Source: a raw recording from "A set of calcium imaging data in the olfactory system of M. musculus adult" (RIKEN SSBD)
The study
In vivo two-photon GCaMP imaging of the adult mouse olfactory system, from sensory neurons to mitral/tufted cells, comparing activity during nasal airflow and during odors at several dilutions.

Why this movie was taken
It is one trial of a concentration series with odor mixtures and blanks. The mouse is living and tracheotomized, with artificial sniffing at one cycle per 0.6 s (inferred). GCaMP3, brighter when calcium rises, reports mitral/tufted cells, inferred to be dendrites in glomeruli; no structure is labelled. The odor is a mixture containing guaiacol, 1:300 (inferred from the file label; proportions unknown). Stimulus times are not recorded; onset near 55 s is inferred, offset unknown. Both panels show the same 509 x 24 µm strip, 0.66 µm per pixel. Top: fluorescence, lightly smoothed. Bottom: dF/F against the mean of 48-53 s, 4 µm blur: black no change, red +30%, yellow +80%, white +150% or more, blue -25%, cyan -50%. The 207 frames, each the mean of 3 scans, are 0.106 s apart, covering 48.0-69.8 s of a 73 s recording. Motion, bleaching and detector offset are uncorrected, and the narrow strip shows little tissue.

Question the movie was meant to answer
Does fluorescence in this strip change with the odor or with the sniff cycle and, if so, where, when and in which direction?

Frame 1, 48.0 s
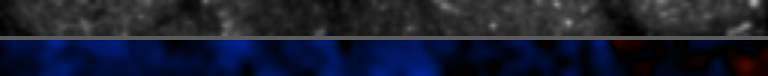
Mitral and tufted cells are the output neurons of the olfactory bulb. Each typically sends one apical dendrite into a glomerulus, where axons of sensory neurons sharing one odorant receptor release glutamate onto it, while periglomerular and other local interneurons shape the response through inhibition. Excitation admits calcium through NMDA receptors and voltage-gated channels, and GCaMP3 reports that rise with some delay and fades more slowly: in beating heart cells its rise takes about 0.06 s and its decay about 0.2 s [PMC4630588], fast enough to follow a 0.6 s sniff. From other work, these cells lock to the sniff rhythm even without odor [PMC7378796], probably in part because some sensory neurons respond to mechanical pressure. The artificial sniff therefore supplies a rhythm every 0.6 s, about six frames, on which the guaiacol mixture may add excitation or inhibition, depending on the glomerulus.

The tissue is now in its pre-odor state, about 7 s before the inferred onset. Diffuse, finely speckled GCaMP3 signal probably comes from dendritic tufts packed in neuropil, with darker gaps that could be glomerular borders or vessels. Calcium signal sits modestly below its own 48–53 s mean across much of the strip, while a small patch at one end is slightly above it. This uneven dip could be the low phase of a sniff-driven cycle, but one frame cannot separate that from spontaneous fluctuation, noise or slight brain movement.

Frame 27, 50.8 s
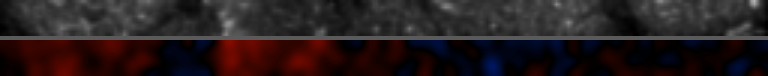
Before any odor, the mitral and tufted dendrites already follow the artificial sniff. Calcium in the main domains rises and falls once per 0.6 s, with crests near 48.2, 48.8, 49.4, 50.0 and 50.6 s, and the domains crest within about 0.1 s of one another. One domain roughly 80 µm wide swings most, averaging about 12% below its mean at 48.4 s and 16% above it at 50.6 s, with fairly sharp edges. The neighbouring end domain keeps the same beat but swings only about 4–9% either way, and the dim gap between them moves less still.

The 80 µm domain also rides on a slower rise: averaged over each sniff, it climbs from about 6% below its mean to about 7% above. Its dendrites probably gain excitability or background drive, while the airflow rhythm continues on top.

The borders probably mark separate glomeruli, whose dendrites share sensory input and electrical coupling. Airflow fits the steady beat, since output neurons lock to the sniff without odor [PMC7378796], and a blank trial of this area shows the same rhythm. Lateral shifts stay below about 0.3 µm with no clear 0.6 s component, so sideways brain movement is an unlikely cause; movement in depth is less easily excluded.

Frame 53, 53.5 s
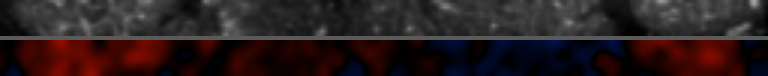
The mitral and tufted dendrites keep cycling with each sniff, and still no odor is expected. The end domain crests near 51.2, 51.8, 52.4, 53.0 and 53.6 s, one sniff apart, at roughly 5–12% above its mean, and the other domains crest with it to within about 0.1 s. The domain beyond the dark gap at the opposite end leads slightly and reaches about +8% at 53.5 s.

The main change is slower and local: the 80 µm domain loses its earlier elevation. Averaged over a sniff it drops to about 7–8% below its mean around 51.5–52.0 s, and its crests at 51.7–52.4 s fail to exceed that mean. At 51.7 s it is therefore still low while its neighbours are at a crest. Its sniff cycle continues, so airflow input has not stopped; background drive or excitability has probably fallen. The same domain wanders in this way in a blank trial, which favours spontaneous fluctuation.

By 53.0 s it crests again just above its mean. Glomeruli therefore share the sniff beat closely here, while each can carry its own slower drift.

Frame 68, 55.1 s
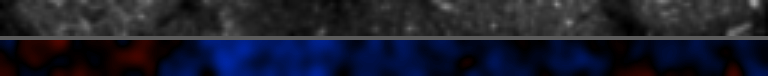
The mitral and tufted dendrites follow every sniff, with no odor response yet. The end domain crests at about +11% at 53.6 s, only +4% at 54.2 s and +9% at 54.8–54.9 s; the domain beyond the dark gap does the same slightly earlier, at about +11%, +5% and +6%. The weak middle crest shows that none of these sniffs is skipped: the dendrites answer each one, but unevenly, probably because airflow drive or local excitability varies from cycle to cycle. Troughs near 53.9 and 54.5 s are shared by most of the tissue.

At 55.1 s the 80 µm domain falls to about 12% below its mean, more than its neighbours. Odor-evoked lateral inhibition through periglomerular cells could do this, but the dip arrives one sniff after the previous trough and is no deeper than several earlier ones, which reached about -10 to -13%. It is therefore probably this domain's ordinary sniff trough, which is larger because its whole cycle is larger. With the inferred onset so close, odor transduction and GCaMP3's own delay would also leave inhibition little time to act.

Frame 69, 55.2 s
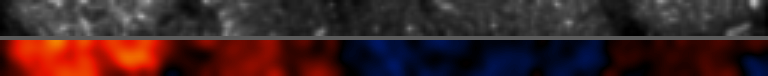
The mitral and tufted dendrites of the end domain abruptly gain calcium, but the first burst probably reports the switch of the air stream more than the guaiacol mixture. In about 0.1 s their signal climbs from near its mean to about 32% above it on average, well beyond the pre-odor swings, while the speckled dendrites brighten in place, which argues against movement. In a blank trial of this area, the same domain jumps at the same time to about +30%. A change in pressure or flow could excite mechanosensitive sensory neurons, whose axons would then release glutamate together; trace vapour in the line is also possible. This frame cannot show whether odor adds to that drive.

The 80 µm domain reverses from about 12% below its mean to 12% above it. An upswing is due in the sniff cycle, but this one-frame step is nearly twice the largest before odor and is not matched in the blank, so it may contain the first odor drive. The domain beyond the dark gap rises only to about +6%, within the pre-odor range, and the middle stays slightly low.

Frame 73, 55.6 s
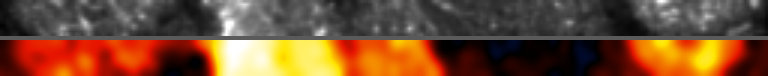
The guaiacol mixture now probably excites the mitral and tufted dendrites of several glomeruli. The 80 µm domain responds most strongly, averaging about +67% at 55.3 s, +110% at 55.5 s and +115% at 55.6 s. The domain beyond the dark gap reaches about +58% and a roughly 60 µm middle domain about +50%; both plateau from 55.4 s. In the blank, the first two stay within about ±10%, so their rises are well explained by odor molecules driving sensory axons to release glutamate. The 60 µm domain rises to about +25% in the blank before sagging, so part of its first step probably comes from the air switch.

The end domain peaks near +55% at 55.3 s and falls to about +32% by 55.6 s. The blank gives almost the same rise and fall, so this early transient needs no odor drive, and its decline is not evidence of odor-evoked inhibition.

The rest of the middle stays near its mean, without clear excitation or inhibition so far. Receptors with different sensitivity to the mixture could set which glomeruli respond first. Sharp borders in stationary tissue argue against movement.

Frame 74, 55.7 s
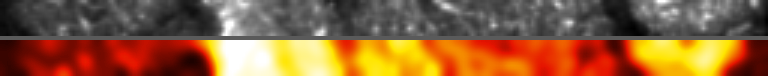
The mitral and tufted dendrites in the rest of the middle, a stretch of roughly 115 µm, now join the response. Their calcium signal jumps from near its mean to about 40% above it in one frame. At the same moment the neighbouring 60 µm domain takes a second step, from about +52% to +73%, and the domain beyond the dark gap steps from about +57% to +80%. This shared second wave, about 0.4–0.5 s after the first, probably belongs to the next sniff, so the 115 µm domain seems to miss the first sniff of odor and respond to the second.

Low-affinity receptors that need odor to build up would explain that. At 1:2700 the same domain has reached only about 10% at this time and at 1:8100 it is near baseline, which favours sensitivity over a fixed inhibitory delay, though inhibition could still contribute. Other work disagrees on whether mitral and tufted timing separates cleanly [PMC7378796; PMC6597857], so lateness does not identify the cell type.

The 80 µm domain averages about +125%, while the end domain falls to about +20%, as it does in the blank. With opposite changes, and the dim gap beside the 80 µm domain only about 10% up, a focus shift or global brightening is unlikely.

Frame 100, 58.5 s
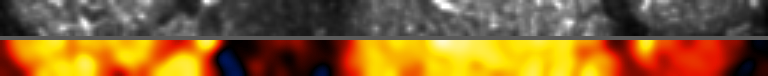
The 80 µm domain loses both its sniff rhythm and its response while the other glomeruli stay excited and answer each sniff. Its mitral and tufted dendrites hold near +120% until 56.4 s and +100% at 57.0 s, then fall to about +43% by 57.5 s and near baseline by 58.5 s. Only faint 0.6 s steps survive on the way. A saturated indicator could hide the rhythm at the peak, but not as the signal falls through levels where neighbours cycle clearly. At 1:2700 and 1:8100 this domain stays above +100% on average over these seconds, so the collapse probably needs strong drive. Depolarization block of the sensory neurons is one explanation; rapid adaptation or presynaptic GABAergic inhibition is another.

The 115 µm domain peaks near +120% at 56.5 s and then swings between about +65% and +110% once per sniff; the 60 µm domain cycles with it. The domain beyond the dark gap adapts, its crests shrinking from +88% to about +50%. The end domain recovers to about +60% at 56.2 s and cycles too, now cresting roughly 0.2 s after the 115 µm domain although the two were in step before odor. In the blank it has returned to baseline, so this renewed drive is odor-evoked. The dim gap beside the 80 µm domain cycles at about +45–80%, with its own timing, so it probably holds a separate group of responding dendrites.

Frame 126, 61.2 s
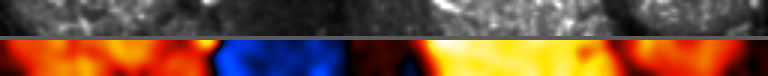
The mitral and tufted dendrites of the 80 µm domain pass from a lost response into lasting suppression. From near baseline at 58.5 s they sink slowly to about -13% by 59.9 s and -18% by 61.2 s, deepest along the domain's edges. Their sniff rhythm nearly vanishes as well, which bleaching or a sniff trough would not do. Blocked or adapted sensory axons that no longer deliver even resting, airflow-driven input fit this best; strong presynaptic or periglomerular inhibition remains possible.

The adjacent 60 µm domain fails step by step: its crests shrink from about +77% at 58.9 s to +67%, +48% and +30% on successive sniffs, and it is near baseline by 61.2 s. It still follows the sniff as it fades, so the drive weakens rather than stopping at once. The 115 µm domain keeps cresting near +95–103%, and the sharp border between them probably separates glomeruli with different inputs.

The surviving domains crest once per 0.6 s in a fixed order. The end domain peaks about 0.2 s after the 115 µm domain on each sniff, which explains why they look out of step. The dim gap beside the 80 µm domain cycles up to almost +80% until 60.7 s, then drops to about +35%, so it loses its drive shortly before the 115 µm domain shows any loss.

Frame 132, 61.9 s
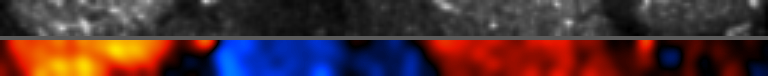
The odor supply has probably ended, and the mitral and tufted dendrites of the 115 µm domain lose most of their excitation. After a last crest near +94% at 61.2 s, their calcium signal falls smoothly to about +55% at 61.5–61.6 s and +20% by 61.9 s. The time constant of roughly 0.4 s lies within GCaMP3's own decay range [PMC4630588], so drive may have stopped close to 61.3 s. The domain beyond the dark gap falls from about +38% to +5%, and the dim gap beside the 80 µm domain also reaches near baseline.

The end domain does the opposite, climbing from about +45% to +72% near 61.4–61.5 s, then easing to about +51%. A blank trial shows a similar jump in this domain just after 61.2 s, the counterpart of its jump at 55.2 s. The extra rise is therefore probably a response to the air stream switching back, arriving on top of its sniff crest. It also places the end of the stimulus near 61.2 s, about 6 s after onset, so the loss elsewhere needs no new inhibition.

The 60 µm domain slips to about 10% below its pre-odor mean, while the 80 µm domain stays near -22%.

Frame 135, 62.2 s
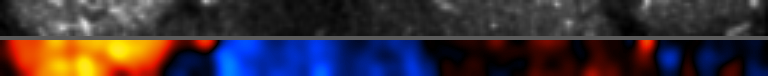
The mitral and tufted dendrites of the 115 µm domain finish losing their odor response while those of the end domain follow another sniff. The 115 µm domain decays from about +21% to +8% by 62.1 s and +4% at 62.2 s, slowing as it goes, as expected when input stops and GCaMP3 unbinds calcium. The end domain edges up from about +51% to +58% by 62.1 s, then holds.

That small rise comes about one sniff after the end domain's previous crest, so these dendrites probably still receive airflow-paced input. In the blank the same domain also makes a small crest here but is back near baseline by 62.2 s. The remaining excitation is therefore probably odor-dependent: odor may linger in the nose or mucus and still drive more sensitive receptors, or the cells may keep firing after their input has weakened. The 115 µm domain makes no matching rebound, so its timing difference from the end domain cannot be the whole explanation for its silence.

Suppression persists in the 80 µm domain at about -23%, and the 60 µm domain reaches about -15%, with little sniff rhythm in either. The domain beyond the dark gap dips just below its pre-odor mean, too weakly to call inhibition.

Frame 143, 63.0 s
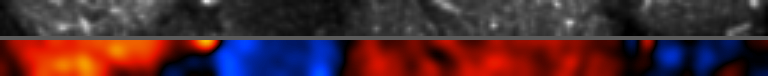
The mitral and tufted dendrites of the 60 and 115 µm domains return to the sniff rhythm after the odor response. The 115 µm domain jumps from about +1% at 62.3 s to +14% at 62.5 s, sags to +4% by 62.8 s and rises to +19% at 63.0 s. The 60 µm domain moves with it, from about -10% to +9%, +1% and +17%. The spacing is one sniff and matches the rhythm before odor, so airflow drive is probably re-emerging; with lateral shifts below about 0.3 µm, sideways movement is a poor explanation.

The end domain falls from about +53% to +37% by 62.5 s, recovers to +46% around 62.7–62.8 s and falls again as the others rise. Its crests follow those of the 115 µm domain by about 0.2 s, as they did during odor, although these domains were in step before it. The timing shift therefore outlasts the probable stimulus.

The 60 µm domain's dip was brief. The 80 µm domain remains about 20% below its pre-odor mean, but shows a faint rise at 62.5 s with its neighbours, so a trace of airflow input may be returning. The domain beyond the dark gap stays slightly low, without the clear sniff cycle it had before odor.

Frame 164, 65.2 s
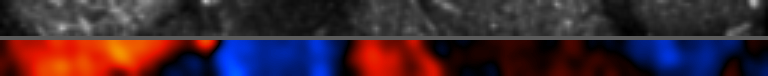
The mitral and tufted dendrites of the 60 and 115 µm domains continue a sniff-paced rhythm but begin to differ in strength. Both crest near +23–26% at about 63.7 s. Over the next two sniffs the 60 µm domain's crests grow to about +29% and +33%, while the 115 µm domain's shrink to about +21% and +17%; by 65.2 s they are near +22% and +4%. The 60 µm domain may be regaining sensory drive or losing inhibition, consistent with separate glomeruli.

The end domain cycles between about +28% and +48%, cresting about 0.2 s after the others on each sniff. The stimulus probably ended several seconds ago, and the blank shows no such elevation, so residual odor drive or slow recovery of its neurons probably sustains it.

The 80 µm domain remains about 20% below its pre-odor mean, but its weak sniff cycle is growing, to about 2% either side. The domain beyond the dark gap settles about 10–13% low. Its sniff cycle nearly disappears, whereas it stays strong in the blank, where slow drift lowers the signal by only about 5%. Bleaching could account for some of the drop but not for the lost rhythm, so genuine suppression or loss of airflow input is probable.

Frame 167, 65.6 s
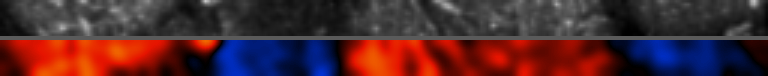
The mitral and tufted dendrites of the 115 µm domain rise again one sniff after their last high point at 64.9 s, so airflow-paced input still drives them. Their calcium signal climbs from about +4% at 65.2 s to +18% at 65.6 s, strongest in small patches, suggesting that dendrites in the domain are not all equally recruited. The 60 µm domain rises with them but from a higher floor, about +22% to +32%. That floor supports some added sustained drive or relief from inhibition, although calcium left over from earlier sniffs could contribute.

The end domain eases from about +36% to +28% near 65.5 s as the others rise, then begins to climb. It lags the others by about 0.2 s within each cycle, and movement affecting all tissue alike would not explain such a difference.

The 80 µm domain shares this upswing in miniature, from about -18% to -13%, with its crest at nearly the same time as its neighbours'. Some airflow input therefore probably reaches it beneath the suppression. The domain beyond the dark gap stays about 11–13% low with almost no rise, so it shows no clear share in this sniff's excitation.

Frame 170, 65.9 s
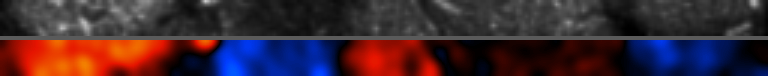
The mitral and tufted dendrites of the 115 µm domain complete another sniff-sized calcium transient just as those of the end domain crest. The 115 µm domain falls steadily from about +18% at 65.6 s to +4% by 65.9 s, as expected when a brief input stops and GCaMP3 unbinds calcium. The end domain climbs from about +32% to +42% by 65.8 s, then eases to +37%. Its crest trails by roughly 0.2 s, the same delay as in the preceding sniffs.

In a repeating 0.6 s cycle, a short lag can look like a long lead. Here the lag is the simpler reading, because the two domains were in step before odor and separated during it. Different receptor sensitivity, lingering odor or local inhibition could set the new timing.

The 60 µm domain slips only to about +20%, so a sharp border with its neighbour reappears, supporting residual drive in a separate glomerulus. The 80 µm domain returns from about -13% to -19%, so its suppression persists beneath a weak sniff cycle; the domain beyond the dark gap stays about 12% low.

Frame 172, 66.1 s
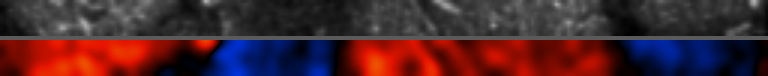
The mitral and tufted dendrites of the 115 µm domain take up the next sniff's input, rising from about +4% at 65.9 s to +17% at 66.1 s. This comes roughly one sniff after their last high point at 65.6 s and reaches almost the same height, as a 0.6 s airflow rhythm predicts. The 60 µm domain joins from its higher floor, going from about +20% to +27%, so the two probably share sniff timing but differ in sustained drive.

The end domain meanwhile decays from about +37% to +27%, repeating its delay relative to the 115 µm domain. Its elevation persists beneath the rhythm, long after the probable end of the stimulus, so lingering odor or slow recovery of its neurons remains a reasonable explanation.

The 80 µm domain rises from about -19% to -12%, as it did in the previous upswing and with the same timing as its middle neighbours. The adjoining end domain is falling at this moment, so stray light from it cannot explain the rise. Some airflow-driven input therefore probably survives the suppression. The domain beyond the dark gap lifts only from about -12% to -9%.

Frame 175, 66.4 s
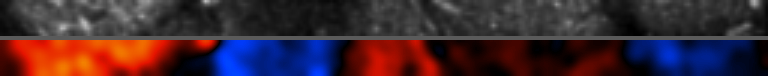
The mitral and tufted dendrites repeat the sniff cycle in the same order: those of the 115 µm domain lose calcium while those of the end domain gain it. The 115 µm domain falls from about +17% to +5%. The 60 µm domain dims from about +27% to +19%, again keeping its higher floor. The end domain rises from about +27% to +38%, one 0.6 s period after its 65.8 s crest of about +42%. Airflow therefore probably still paces these glomeruli at different phases. The end domain's crests are slowly shrinking, from about +48% around 64 s, so its sustained excitation seems to be waning even as the rhythm continues.

The 80 µm domain sinks again, from about -12% to -18%, in step with the 115 µm domain. This second matching cycle strengthens the case for weak surviving airflow input beneath its suppression. Scattered light from the 60 µm side or slight movement in depth could still add to it. The domain beyond the dark gap remains about 12% low with little cycle of its own.

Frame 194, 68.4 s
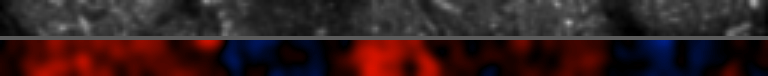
The mitral and tufted dendrites of the 80 µm domain begin to escape suppression as those of the end domain lose excitation, so both odor aftereffects seem to be fading. Each sniff's crest brings the 80 µm domain nearer its pre-odor level: about -10% at 66.7 s, -12% at 67.2 s, -6% at 67.9 s and -2% at 68.4 s. Between crests it still sinks to about -15 to -18%, so recovery is incomplete. Waning inhibition or returning sensory input could explain it; bleaching could not.

The end domain falls from about +38% to +13–18% in its troughs, still cresting about 0.2–0.3 s after the 80 µm domain. The 115 µm domain swings weakly near its pre-odor level and crests within about 0.1 s of the 80 µm domain, so these two remain nearly in step, with the 80 µm domain slightly ahead. That lead makes spillover light from the 115 µm domain an unlikely explanation.

The 60 µm domain stays near +20–25%, but its sniff swings shrink to about 2% either side. Its raised level therefore no longer follows each sniff, as if sustained drive had replaced phasic input. The domain beyond the dark gap also becomes less negative at 68.4 s, at a sniff crest.

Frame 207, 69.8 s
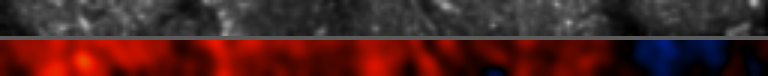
The mitral and tufted dendrites of the 80 µm domain have probably escaped suppression and resumed sniff-paced excitation. Their calcium signal first sinks to about -12% at 68.7 s, rises to +12% near 69.1 s, dips to -3% at 69.4 s and reaches +22% at 69.7 s. Troughs and crests are each about one sniff apart, and the swings are at least as large as before odor, so the growing rhythm of the previous seconds now lifts the domain above its pre-odor mean. Either waning inhibition or sensory axons recovering their airflow response would release these dendrites. The whole domain changes in place, although a bright strand along its edge exaggerates the rise there.

The end domain crests at about 68.8 and 69.4 s, in those troughs, so its sniff delay persists. It swings between about +13% and +27%, and the 60 µm domain holds near +15–25% with only faint cycling; some excitation therefore outlasts the suppression. The 115 µm domain cycles weakly around its pre-odor mean. The domain beyond the dark gap swings between about -10% and -1%, so it too seems to be regaining a weak sniff rhythm, although it remains low on average.

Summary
Mitral and tufted dendrites receive glutamate from sensory axons within glomeruli, and local interneurons shape their responses. Before odor (48–55 s), every glomerulus-sized domain cycles once per 0.6 s sniff, by roughly 3–8% either way and nearly in step. At 55.2 s the end domain jumps, but a blank trial shows the same jump, so this probably reports the air stream switching. From 55.3 s the 80 µm, 60 µm and beyond-gap domains rise, and at 55.7 s the 115 µm domain joins, probably on the second odor sniff. All but the 80 µm domain then keep strong sniff cycles. The 80 µm domain averages about +125%, loses its rhythm, returns to baseline by 58.5 s and is about 20% below it by 61.4 s. Depolarization block of sensory neurons, adaptation or inhibition could explain this. The 60 µm domain fades over successive sniffs by 61.2 s. Near 61.2 s the odor probably ends: the 115 µm and beyond-gap domains lose their response within about 0.8 s, while the end domain gives a second switch-like jump. Afterwards the end domain stays raised and declines slowly, the 60 µm domain regains a raised floor, and the beyond-gap domain stays low. The 80 µm domain's rhythm grows back and carries it above baseline by 69.1 s.

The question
Yes, to both parts, in one trial checked against one blank. Odor: fluorescence rises from 55.3 s in the 80 µm, 60 µm and beyond-gap domains and from 55.7 s in the 115 µm domain; the end domain's odor drive becomes distinct from its switch response by about 56 s. Fluorescence later falls below baseline by about 20% in the 80 µm domain, briefly by about 15% in the 60 µm domain, and by about 10% beyond the dark gap. Sniff: a 0.6 s rhythm is present in the tissue domains from the first second. It grows to roughly 10–20% either way in most domains during odor and nearly vanishes in the 80 µm domain. After odor it is clear in the end and middle domains, weak beyond the gap, and slowly recovers in the 80 µm domain. No airflow or valve record confirms timing. Lateral movement is too small and has the wrong timing to explain the rhythm, but movement in depth is not excluded. The uncorrected detector offset shrinks all percentages, most in dim domains.

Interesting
1. The most strongly excited domain loses its sniff rhythm and becomes the most suppressed. At 1:2700 and 1:8100 it stays excited and rhythmic through the stimulus, while a strong acetophenone mixture causes the same collapse. Strong drive is therefore probably required, as depolarization block or adaptation predicts; inhibition is not excluded. Imaging calcium and glutamate release in the axons across dilutions, then blocking GABA receptors, would separate these.

2. Odor shifts sniff timing between glomeruli. The end domain moves from nearly in step with the 115 µm domain to about 0.2 s behind it, and the delay lasts to the end here. At 1:2700 a similar delay disappears after the stimulus; the blank shows no lasting one. Receptor sensitivity, lingering odor or local inhibition could set it. Recorded airflow, varied sniff rates and cell-type-specific GCaMP would test it.

3. The end domain answers the air switch at both onset and offset, even in the blank, and the 60 µm domain rises modestly while the blank line is on. Mechanosensitive sensory neurons or trace vapour could cause this. Without the blank, the first response would be mistaken for odor. Changing flow without changing odor, and repeated blanks, would separate the two.

